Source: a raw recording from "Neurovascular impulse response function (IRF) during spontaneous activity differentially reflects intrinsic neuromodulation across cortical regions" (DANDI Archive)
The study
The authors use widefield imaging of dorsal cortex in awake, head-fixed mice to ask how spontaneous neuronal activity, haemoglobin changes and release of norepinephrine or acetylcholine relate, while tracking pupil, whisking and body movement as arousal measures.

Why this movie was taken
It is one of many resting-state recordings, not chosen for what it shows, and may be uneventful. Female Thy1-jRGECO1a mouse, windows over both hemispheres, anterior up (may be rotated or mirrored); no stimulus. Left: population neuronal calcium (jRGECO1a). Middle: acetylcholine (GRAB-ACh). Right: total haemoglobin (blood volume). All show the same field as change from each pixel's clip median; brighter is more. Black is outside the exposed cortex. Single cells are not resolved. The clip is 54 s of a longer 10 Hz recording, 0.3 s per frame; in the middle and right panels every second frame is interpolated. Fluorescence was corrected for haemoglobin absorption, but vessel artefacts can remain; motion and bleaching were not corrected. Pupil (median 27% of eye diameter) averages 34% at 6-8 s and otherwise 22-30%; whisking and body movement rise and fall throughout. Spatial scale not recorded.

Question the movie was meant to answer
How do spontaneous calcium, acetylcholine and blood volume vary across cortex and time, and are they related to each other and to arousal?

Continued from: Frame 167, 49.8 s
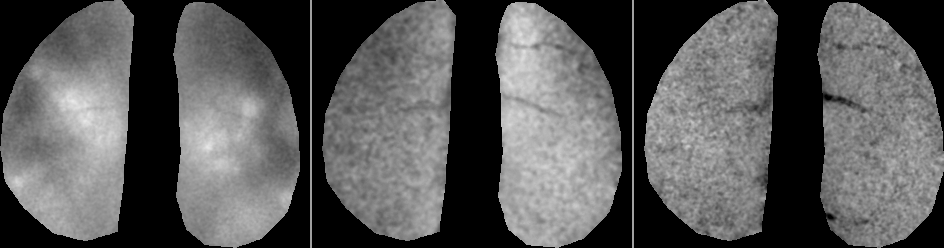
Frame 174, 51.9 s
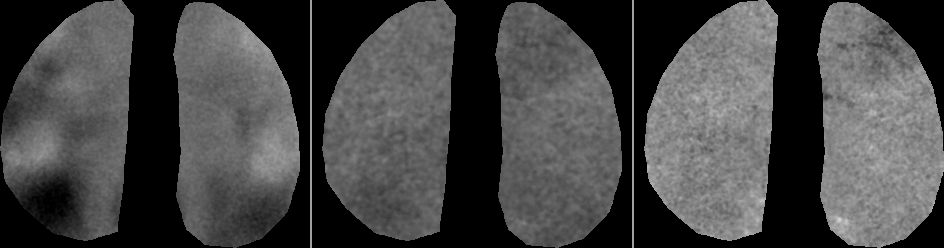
Cortex gives one more widespread activation, then falls into a patchy state where visual networks probably fall silent beside active somatosensory ones. The activity of 49.8 s fades within 0.6 s, leaving lateral foci. Broad, mirrored calcium bands return at 50.7 s, suggesting shared callosal or thalamic drive, and acetylcholine reaches about 2.3% above its median at 51.0 s, one of its larger peaks, highest in right anteromedial cortex. Body movement averages about three times its median over 50-52 s. By 51.9 s lateral areas are active on both sides, while posterolateral neurons are quiet, far more deeply on the left. The left silence begins weakly at 51.6 s and deepens within 0.3 s, as expected of a local down state under partly shared drive.

Acetylcholine dips at 50.4 s, peaks at 51.0 s and is back near its median by 51.6 s. The first two swings oppose haemoglobin and vessel lines brighten at 51.0 s, so blood undercorrection probably adds to them. Tissue haemoglobin changes less during the final fall, so waning release is plausible.

Right anterior blood volume dips by 51.6 s although calcium there had recovered since 50.4 s, so neurovascular coupling does not obviously explain it, and it is passing.

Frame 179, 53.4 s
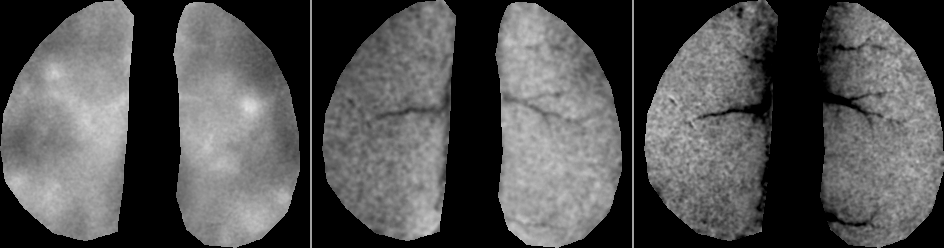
Local pyramidal networks keep switching rapidly in low cholinergic tone until a shared drive recruits cortex broadly. Left posterolateral neurons, probably visual, are silent at 52.2 s, recover by 52.5 s and are silent again at 52.8 s, when the right hemisphere also falls to its deepest low and only oblique bands of lateral activity, weaker on the right, remain. By 53.1 s calcium surges beside the midline of both hemispheres, probably in retrosplenial and adjacent medial cortex, with paired lateral foci. By 53.4 s it is widespread, with roughly matched foci away from the midline. This resembles the 36.9 s burst and suggests callosal or thalamic coordination.

Acetylcholine is low at 52.8 s and high at 53.4 s, especially on the right; 53.1 s is interpolated, so its onset cannot be ordered against the burst. Release is plausible, but tissue haemoglobin falls slightly and midline vessels darken, so movement or undercorrection may contribute. The vessels darken in both panels, opposite to the tissue acetylcholine rise, whereas at 42.6 s they brightened, so no single correction error explains the signal.

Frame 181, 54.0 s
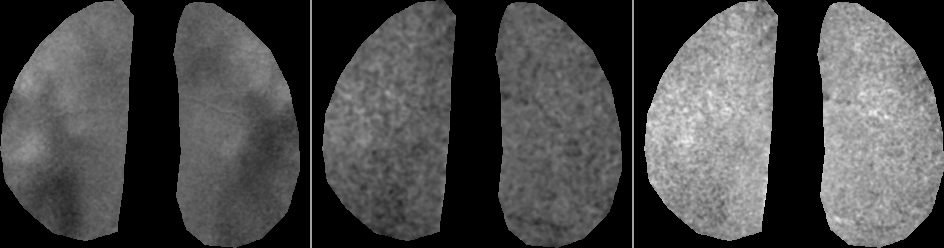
The shared drive lapses almost at once, and local pyramidal networks return to down states that differ between hemispheres, much as after the 42.6 s burst. By 53.7 s lateral neurons are quiet on both sides, while left anterolateral and central patches outlast the general decline. By 54.0 s the left lateral area is active again and silence lies in left posterolateral cortex, whereas right lateral to posterolateral silence only deepens. The shift on the left could be a travelling down state or separate local switches.

Acetylcholine signal falls in both hemispheres, most on the right, as haemoglobin rises almost everywhere and midline vessels regain theirs. Hyperaemia after the burst is possible, but the rise does not match its foci, and this repeated opposed swing weakens the case for large cholinergic release at 53.4 s. Within the left hemisphere, however, both signals are higher laterally than posteriorly, so simple undercorrection cannot explain everything; some waning of release remains plausible.

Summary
In awake cortex, local, callosal and thalamic inputs drive pyramidal networks, basal forebrain axons release acetylcholine, and arterioles adjust blood volume. Here, brief episodes of broad, mirrored calcium activity and raised acetylcholine signal (about 0-1.2, 5-7, 10, 19, 23.4, 30-31, 37.2, 39.6, 42.6, 47, 50-51 and 53.4 s) alternated with low-acetylcholine periods (about 3, 14, 25.8-26.4, 34-36, 42.0, 45 and 52.8 s). In these low periods local areas switched between activity and silence within 0.3-0.6 s, often in mirrored patterns but sometimes mainly in one hemisphere, as at 34.5 s. Blood volume, taken relative to the rest of cortex, followed local calcium by about 1 s, as seen posteriorly (5-6.6 s), anterolaterally (21.6-23.4 s) and in left central cortex (28.8-30.6 s), consistent with arteriolar dilation. Many acetylcholine peaks coincided with midline vessels losing haemoglobin signal, so movement or imperfect blood correction probably shaped their size. At 54.0 s acetylcholine and calcium were near their medians on average, with local silences.

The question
The movie answers much of this. Calcium varies fastest and most regionally; acetylcholine is broader, and the two rise and fall together (r about 0.8 for cortical means), including the double burst at 5-7 s. Both track behaviour: in 2 s averages, whisking correlates with cortical calcium (r 0.89) and acetylcholine (0.83), body movement more weakly (about 0.5), and another recording of this mouse agrees (0.7). The pupil follows in the next 2 s bin (about 0.6) better than in the same bin (0.3), as after whisker twitches in other work [PMC13326863]; cholinergic axons also rise at whisking onset [PMC10238096]. Movement artefact may inflate the acetylcholine link. Once the shared, cortex-wide calcium component is removed, the remaining local patchiness is greater when acetylcholine is low (r -0.56), although raw spatial contrast does not differ. Blood volume relates to calcium mainly locally, with a peak correlation near 0.4 at 0.9-1.2 s and almost none at zero lag; its cortex-wide swings (19.2-19.8, 42.6-43.2 s) fit movement or pressure better and do not follow whisking clearly. Causality cannot be judged.

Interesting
1. Single-hemisphere silences: left anterolateral neurons went quiet at 32.4 s, much of left lateral and posterior cortex at 34.5 s, and left lateral neurons at 42.3 s while right cortex was spared. At 48.6 s a left anterolateral silence was joined by the right 0.3-0.6 s later. Medial cortex, in contrast, is almost always matched (left-right r 0.96, lateral 0.5). These could be local down states in an awake animal. The calcium drop is clear, the mechanism uncertain. Bilateral electrophysiology, with and without callosal silencing, would test it.

2. An apparent but doubtful travelling wave: left calcium appeared in anterolateral, lateral and then oblique central cortex at 25.8-26.4 s. Lateral cortex was already active at 25.2 s and the same patterns recur alone at other times, so areas taking turns is the simpler reading. Phase analysis of the full 10 Hz data would decide.

3. A recurring right anteromedial acetylcholine maximum: this region also shows some of the deepest lows, with about 1.4 times the average swing, and does so again in another recording of this mouse. Higher sensor expression or gain is therefore likelier than special release there, though denser cholinergic input is possible. An acetylcholine-insensitive mutant sensor, expression mapping and cholinergic axon imaging could separate these.

